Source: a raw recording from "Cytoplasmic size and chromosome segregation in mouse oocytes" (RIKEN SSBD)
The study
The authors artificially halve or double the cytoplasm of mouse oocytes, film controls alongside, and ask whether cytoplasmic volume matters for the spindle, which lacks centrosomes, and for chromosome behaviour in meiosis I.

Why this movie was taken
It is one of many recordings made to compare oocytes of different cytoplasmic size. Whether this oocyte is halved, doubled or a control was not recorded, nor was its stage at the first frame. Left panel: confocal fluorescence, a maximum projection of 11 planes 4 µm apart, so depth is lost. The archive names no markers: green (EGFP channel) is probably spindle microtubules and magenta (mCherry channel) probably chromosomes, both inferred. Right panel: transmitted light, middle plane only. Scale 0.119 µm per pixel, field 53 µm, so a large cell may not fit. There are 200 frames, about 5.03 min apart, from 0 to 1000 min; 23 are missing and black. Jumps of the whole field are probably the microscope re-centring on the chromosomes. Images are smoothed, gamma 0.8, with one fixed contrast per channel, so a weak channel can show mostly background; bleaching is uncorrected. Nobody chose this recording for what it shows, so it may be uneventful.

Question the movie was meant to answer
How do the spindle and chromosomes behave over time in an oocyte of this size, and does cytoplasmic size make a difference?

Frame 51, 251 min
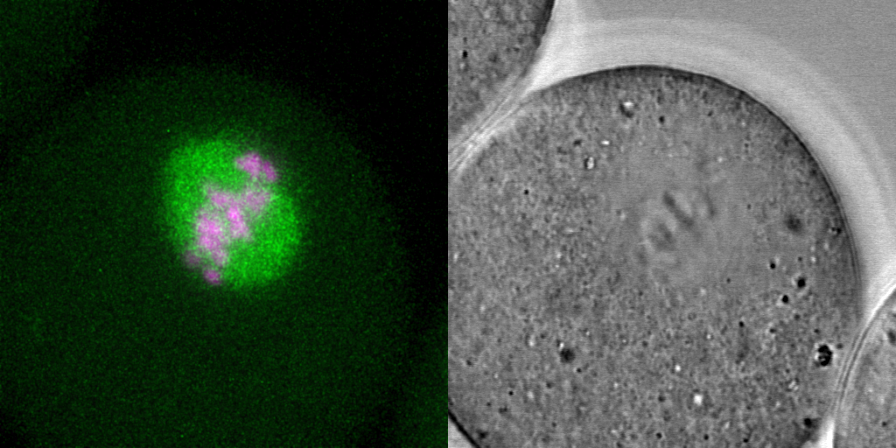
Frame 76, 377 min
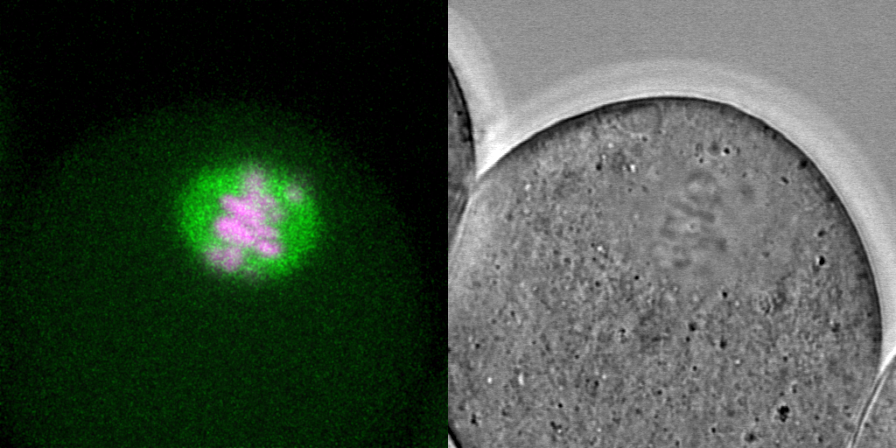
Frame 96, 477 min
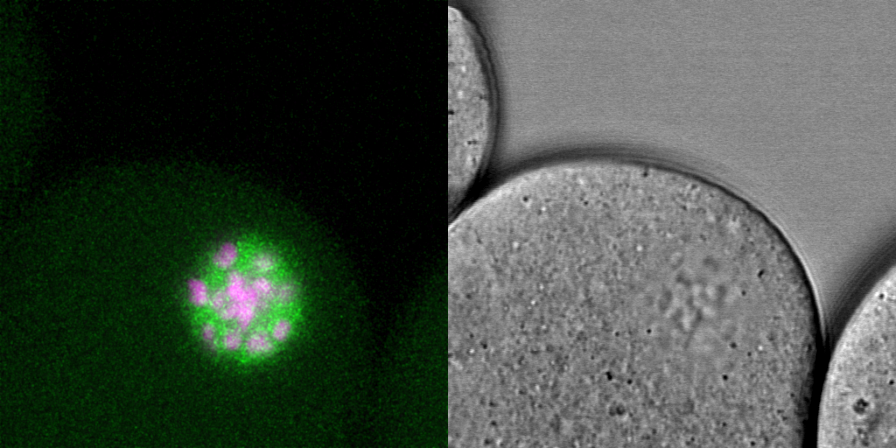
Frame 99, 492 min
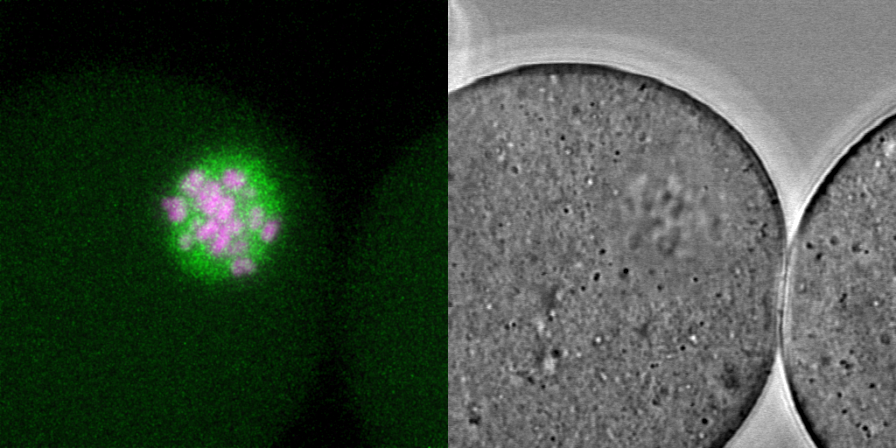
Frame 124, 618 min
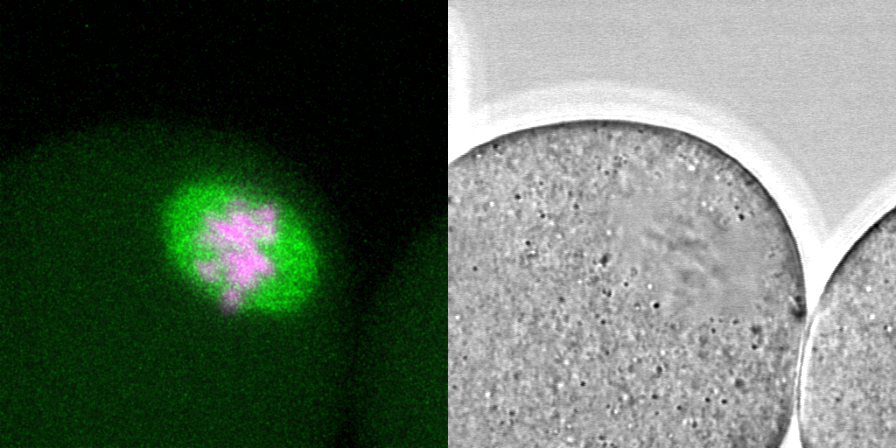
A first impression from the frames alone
A bipolar spindle holds its homologues together for more than 12 h without anaphase. Two microtubule-rich ends are visible by 191 min and the bivalents gather into a band by 231 min. No separating chromosome groups, bud or furrow appear through 945 min, about 15 h after envelope breakdown. Mouse oocytes usually reach anaphase I several hours earlier, and two oocytes in the notes did so within 7 h of breakdown. The diameter of about 52 µm would fit a halved oocyte, in which a single bad bivalent is reported to delay anaphase (PMC3220673). That link is a guess because treatment was not recorded. Photodamage, handling damage or poor maturation competence could give the same arrest.

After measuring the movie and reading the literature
A small mouse egg cell that never divided
One unusually small mouse egg cell (1 of 4 filmed cells examined) built a two-ended spindle but kept its chromosomes in one group for about 15 hours, while two larger cells with the same date label split theirs after about 6.7 hours; the cause was not tested.

Tests of cause are missing: no treatment record, checkpoint marker, cyclin reporter, inhibitor or light-dose series was available. What follows establishes an outcome in one cell, not a mechanism.

A mouse oocyte normally dissolves its nucleus, builds a spindle and, some hours later, pulls paired homologous chromosomes apart and discards one set in a polar body. This oocyte did the first two and not the third. Its nucleus disappeared between 20 and 25 min. By frame 41 the green structure was two-ended, about 22 um long, with stretched bivalents at frames 50-75. Until the cell left the field at about 945 min the chromosomes stayed in one cluster, with no bud or furrow in the frames viewed.

Anaphase should split the DNA signal in two, and the measurement sees this in both dividing controls: L8 4,756 to 2,387 + 2,106, L10 4,182 to 2,078 + 1,990. Here it stays near 3,700-4,500 from frame 149 to 189, no lower than earlier. A missed anaphase is very unlikely; black frames hide at most about 15 min at a time, and projection alone would not hide hours of separation.

Projection does limit two other parts of the claim. Rounder views mean that unbroken bipolarity is not shown. Nor is it shown that homologues stayed joined: counts do not double, but the counter failed its calibration, and late texture width (0.73-0.84 um) overlaps meiosis-II chromosomes in L10 (0.72-0.81) rather than its bivalents (0.88-1.06). Tilt or compaction could explain this; so could separation in place.

Of four cells, two divided: L8 and L10, about 73 and 79 um wide, same date label, 6.6-6.8 h after envelope breakdown. This one, about 52 um, had not after 15.3 h. The fourth, 4_2_L10, had not by 8.6-8.8 h, but is censored, broke down late and had diffuse chromatin. The followed cell lacks a visible zona yet has a nucleolus and chromatin extent like the large cells. That suggests removed cytoplasm, roughly a third remaining; it is an inference.

Cause cannot be decided. The source abstract says large cytoplasm dilutes anaphase inhibitors, but also that smaller cells biorient more efficiently. In PMC3220673, the nearest paper opened, halves with 1, 19 or 20 bivalents kept whole-oocyte timing, against half-size alone as the cause. Handling damage, light-induced DNA damage and individual failure remain open. What is left as new is a single long arrest of a familiar kind, possibly already plotted in Figure 1C, which could not be read.

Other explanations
1. Photodamage or DNA damage from imaging (within the 45% class). For: DNA damage arrests meiosis I through the checkpoint without visible attachment loss (PMC5665484). Against: 2 of 2 oocytes with the same date label and interval divided, assuming equal light; a small cell could be more sensitive. Light dose not tested.

2. Size-dependent delay by a stronger checkpoint, as the first reader suggested (about 20%). Evidence as in the best explanation; untested, with 1 clearly small cell.

3. Maturation incompetence (about 15%). For: small cell; incompetent oocytes commonly arrest in meiosis I (established knowledge). Against: chromatin rings the nucleolus at frames 4-5 (radial peak), as in L8 and L10, and GVBD was prompt. The radial profile separates 4_2_L10 from the others only weakly; the difference there is mainly visual.

4. Homologues separated in place without anaphase, an end state rather than a cause (about 15%). For: late chromosomes look finer and late texture width overlaps meiosis-II values. Against: object counts do not double, but that counter is blunt.

5. Hidden anaphase I, the later spindle being meiosis II (<3%). For: the same fine late texture. Against: total DNA signal does not halve, whereas it does in both dividing controls.

6. Switch of cell by re-centring (<3% up to frame 189). Spindle and neighbours are traceable across jumps at frames 82-104 and 160-164. The tracker does move to another small cell after about frame 190.

7. Projection artefact. A maximum projection could hide a separation along the optical axis, but a full split lasting hours with cell rotation and repeated side views is unlikely to stay hidden, and a budded polar body inside the stack would appear as a second mass. DNA outside the 11-plane stack would lower the total, which was not seen. The projection does limit the bipolarity, alignment and homologue claims.

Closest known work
Nearest opened: PMC3220673 (passages), bisected zona-free mouse oocytes. Same: half-size oocytes in meiosis I; bivalents activate the checkpoint. Different: halves with 1, 19 or 20 bivalents had cyclin B1 destruction timing like whole oocytes (195-220 min on their clock); the delay was relative to chromosome-free halves. It concerns a bivalent being present, not a 'bad' one, so the first reader's citation is misread. Left as new: only that one zona-free cell of about a third volume stayed undivided for 15.3 h.

PMC5665484 (opened): DNA damage gives a checkpoint-dependent meiosis-I arrest without attachment loss. Same: arrest with a spindle present. Different: drug-induced, checkpoint measured.

PMC7253481 (opened by passage search): 2020 paper from the Kitajima laboratory with Kyogoku among the authors; the search terms on size and halving returned only the header, nothing relevant.

PMC8082495 (abstract only): NSN versus SN oocytes; relevant to the incompetence rival only.

PMC5171862, PMC4768169 and PMC2947517 (abstracts only): meiosis-I arrest or its disturbance after loss of a protein; different cause.

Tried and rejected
Peak counting to detect 20 to 40 chromosome splitting: its calibration failed. Autocorrelation width: it went against the reading that homologues stayed joined, but is confounded by tilt and compaction. Isolated-object DNA fraction: no isolated late objects. Plate width along the spindle axis: unstable when the spindle was nearly round or seen end-on, and unusable for L8 and L10. Green-contour circle fitting failed on some frames, for example main 158 and early frames of the larger cells; a stricter fit was used. Automatic nucleolus detection failed on a few frames (main 6, other2 3), not used; the radial profile only weakly separated ringed from diffuse chromatin. The neighbouring oocyte and the 20 um cell seen after frame 160 were not counted: neither stage nor origin could be decided.

